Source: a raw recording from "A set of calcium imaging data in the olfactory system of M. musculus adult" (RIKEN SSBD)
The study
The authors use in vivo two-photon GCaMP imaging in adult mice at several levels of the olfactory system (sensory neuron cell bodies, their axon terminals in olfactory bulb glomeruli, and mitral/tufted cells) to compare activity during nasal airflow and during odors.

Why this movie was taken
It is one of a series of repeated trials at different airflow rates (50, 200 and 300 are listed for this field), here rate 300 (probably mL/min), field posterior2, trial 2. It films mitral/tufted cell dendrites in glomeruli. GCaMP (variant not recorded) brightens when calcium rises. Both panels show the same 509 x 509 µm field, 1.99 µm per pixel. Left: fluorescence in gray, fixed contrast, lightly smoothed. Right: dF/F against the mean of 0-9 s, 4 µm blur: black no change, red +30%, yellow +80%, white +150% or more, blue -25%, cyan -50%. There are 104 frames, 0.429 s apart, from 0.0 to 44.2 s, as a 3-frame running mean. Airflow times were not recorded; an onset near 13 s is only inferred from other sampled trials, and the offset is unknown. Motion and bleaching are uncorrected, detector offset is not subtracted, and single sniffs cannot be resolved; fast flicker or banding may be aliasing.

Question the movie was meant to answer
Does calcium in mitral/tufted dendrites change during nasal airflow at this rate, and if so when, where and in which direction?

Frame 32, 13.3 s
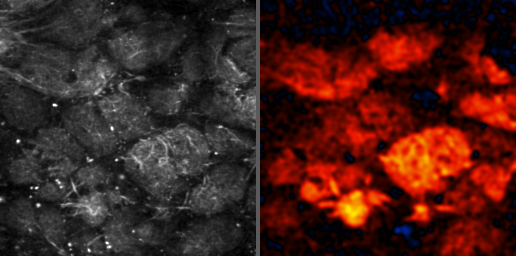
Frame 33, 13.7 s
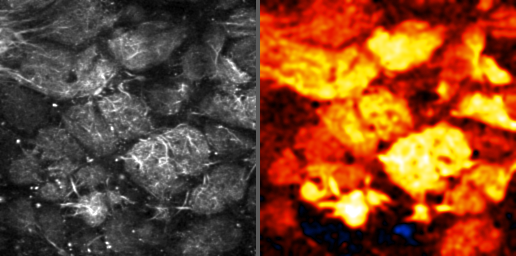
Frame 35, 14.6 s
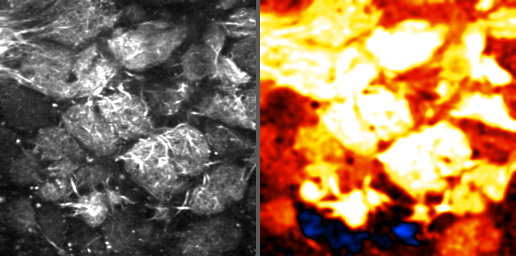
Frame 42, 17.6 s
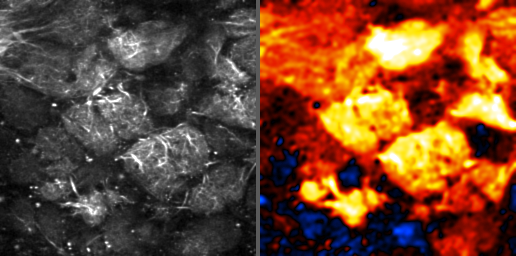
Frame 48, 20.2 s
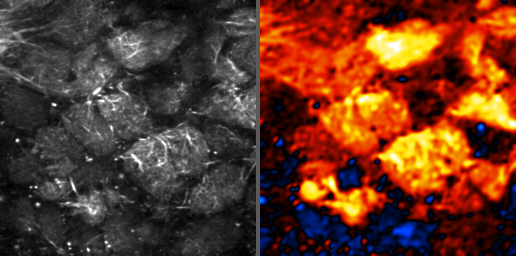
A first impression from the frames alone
Two glomeruli swing from suppression during the response to excitation after it. Dendritic calcium in these tufts lies below its mean while neighbours are strongly active (about -10% and -22% in the notes). It crosses to clear excitation as the neighbours fall: about +65% near 25.7 s in the inner one, and about +25-30% by 30 s in the small lower-edge one. Fading scattered light cannot produce a gain, and whole-glomerulus outlines argue against movement. The two differ in speed: one peaks within about 2 s of the fall, the other builds for about 6 s. One rebound mechanism therefore may not fit both. Rebound after lateral inhibition, suppressed sensory input that returns, and a lingering odour are all open. The notes report the same reversals in the other trials at this rate.

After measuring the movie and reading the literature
Two silenced glomeruli light up when airflow stops
In a mouse's smell center, two small clusters of nerve endings dim while most of the field responds to air blown through the nose and brighten above their resting level as that response ends, and one of them brightened most in the single trial with the weakest airflow.

Mitral and tufted cells carry the olfactory bulb's output, and their dendrites gather in glomeruli, each fed by one class of sensory neuron. Here air, apparently without added odour, passes through the nose. Most of the field brightens from 13 s and, at rates 200 and 300, falls between 23 and 24.5 s. I infer that flow stops near 23 s; no timing came with the record.

Two glomeruli do the opposite, as the first reader said. The inner one falls about 10% below rest, then reaches +62% at 25.8 s. The small one falls about 22%, then climbs to +32% at 30 s. This repeats in 4 of 4 trials at rate 300 and in the one rate-200 trial. Drift is too small to cause it, and it survives subtraction of the surround. The small glomerulus fluctuates spontaneously and is silenced during the response, so its gain is less striking than its percentage. Of 8 suppressed patches, 3 later rise above +10% and 5 do not, so suppression alone does not produce a late gain.

The cause is untested. There is no breathing trace, sensory-input signal or drug, and the decisive rate-50 evidence is one trial. With that limit, the movies argue against rebound as the main account of the inner glomerulus. At rate 50 it dips briefly, turns to +41%, then jumps to +103% near 24 s. Its jump is 60-69 points at rate 300, 79 at 200 and 63 at 50, although it was already excited at 50. At that moment in the rate-50 movie 0.19% of pixels fall appreciably and 6.45% rise, so no visible drop in neighbours releases it. A separate excitation at the end of flow fits better.

One measurement goes the other way. As a ratio the jump is 1.65-1.83 at 200 and 300 but 1.45 at 50. A rebound or release component therefore remains possible. The early turn at rate 50 follows the neighbours' decline by about 1.7 s, which suggests inhibition graded with neighbouring activity.

The small glomerulus scales differently, with jumps of 50-54, 46 and 32 points at 300, 200 and 50. This supports the reader's doubt that one mechanism fits both, and rebound stays a fair candidate there.

Inhibited, rebound and offset responses to odours are known in the bulb, as are reversals with stimulus strength. What remains less familiar is one glomerulus changing sign with airflow and gaining again at its end. The probable source paper could not be opened and may already plot it. Imaging the same glomerulus's sensory terminals with a breathing trace and varied flow duration would decide.

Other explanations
1. Rebound scaled to preceding inhibition.
- For: order of events; 4 of 7 inhibited juxtaglomerular neurons rebounded in PMC3578271; A's fold change is smallest at rate 50.
- Against: A's late peak is highest, and its additive jump not smaller, where it had already been excited for several seconds; 5 of 8 suppressed patches show no late gain above 10%.
- About 0.15 for A, 0.3 for B.

2. Ongoing excitation in A unmasked when neighbours fall.
- For: the early reversal at rate 50 and order of rates.
- Against as the whole story: the second jump with almost no visible fall (0.19% of pixels). Neighbours outside the field or plane are unseen.
- About 0.2 alone, likely a contributor.

3. Returning sensory input, changed breathing, or room odour after flow.
- For: mitral/tufted suppression is nearly always accompanied by reduced glutamate (PMC8059884); offset responses can follow sniff bursts (PMC3610170).
- Untested here. This is a possible source of the late drive rather than an exclusive rival; about 0.35 as that source.

4. Slow diffuse or adjacent signal in B.
- For: B's late trace correlates 0.68-0.77 with the adjacent patch and 0.75-0.87 with the dark gap at rate 300.
- Against: B survives ring subtraction.
- About 0.15.

5. Movement, focus, bleaching, scatter or display: about 0.03. Reproducible axial movement is not measured directly.

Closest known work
NEAREST: PMC3578271 (passages read), juxtaglomerular neurons in mouse bulb. Same: inhibited and offset responses in cells and glomerular regions (11% and 2% of 91 regions) and rebound spiking in 4 of 7 inhibited neurons. Differs: odour stimulus and bulk-loaded dye. Left as new, against what I read: a mitral/tufted glomerulus suppressed by strong airflow, excited during weak airflow, with a further jump at the apparent end of flow at all three rates.

PMC11908152 (passages read): awake mitral/tufted glomeruli. More excitation brings more suppression, and some glomeruli rise then fall with stimulus strength, as A does from 50 to 300. Differs: odour concentration; no offset jump in the passages read.

PMC8059884 (passages read): suppression usually mirrored in glutamate input. Differs: odour; no offset swing read.

PMC3610170 (passages read): odour-offset responses with sniff bursts; breathing unrecorded here.

PMC8127944 (passages read): cites tufted-cell rebound only as a reason to extend its window.

PMC13116878 (passages read): cites airflow responses in about half of glomeruli in sensory axons; itself about basal activity.

PMC3027679 (passages read): flow rate reshapes rat mitral/tufted odour responses; no offset swing in the passages read.

PMC7378796 (passages read): sniff locking; used for the source citation.

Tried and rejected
- Drift: measured and simulated, too small.
- Surrounding light: ring subtraction removes neither swing.
- Bleaching or baseline shift: strong responders and A return to about baseline.
- Colour-scale clipping: the unsaturated gray panel shows the same signs and order.
- Running mean and projection: averaging 3 frames blurs times by about half a second and the 4 µm blur mixes edges. Neither turns a 9 s dip into a 10 s gain. The data are a single optical plane, not a depth projection, so out-of-plane tissue can contribute.
- Simple rebound by depth: not supported by A's additive jump, but the fold change goes the other way.
- 'Only two': 3 of 8 suppressed patches swing.
- Not tested: movies 50_3 and 200_2, because the five-movie limit was used.

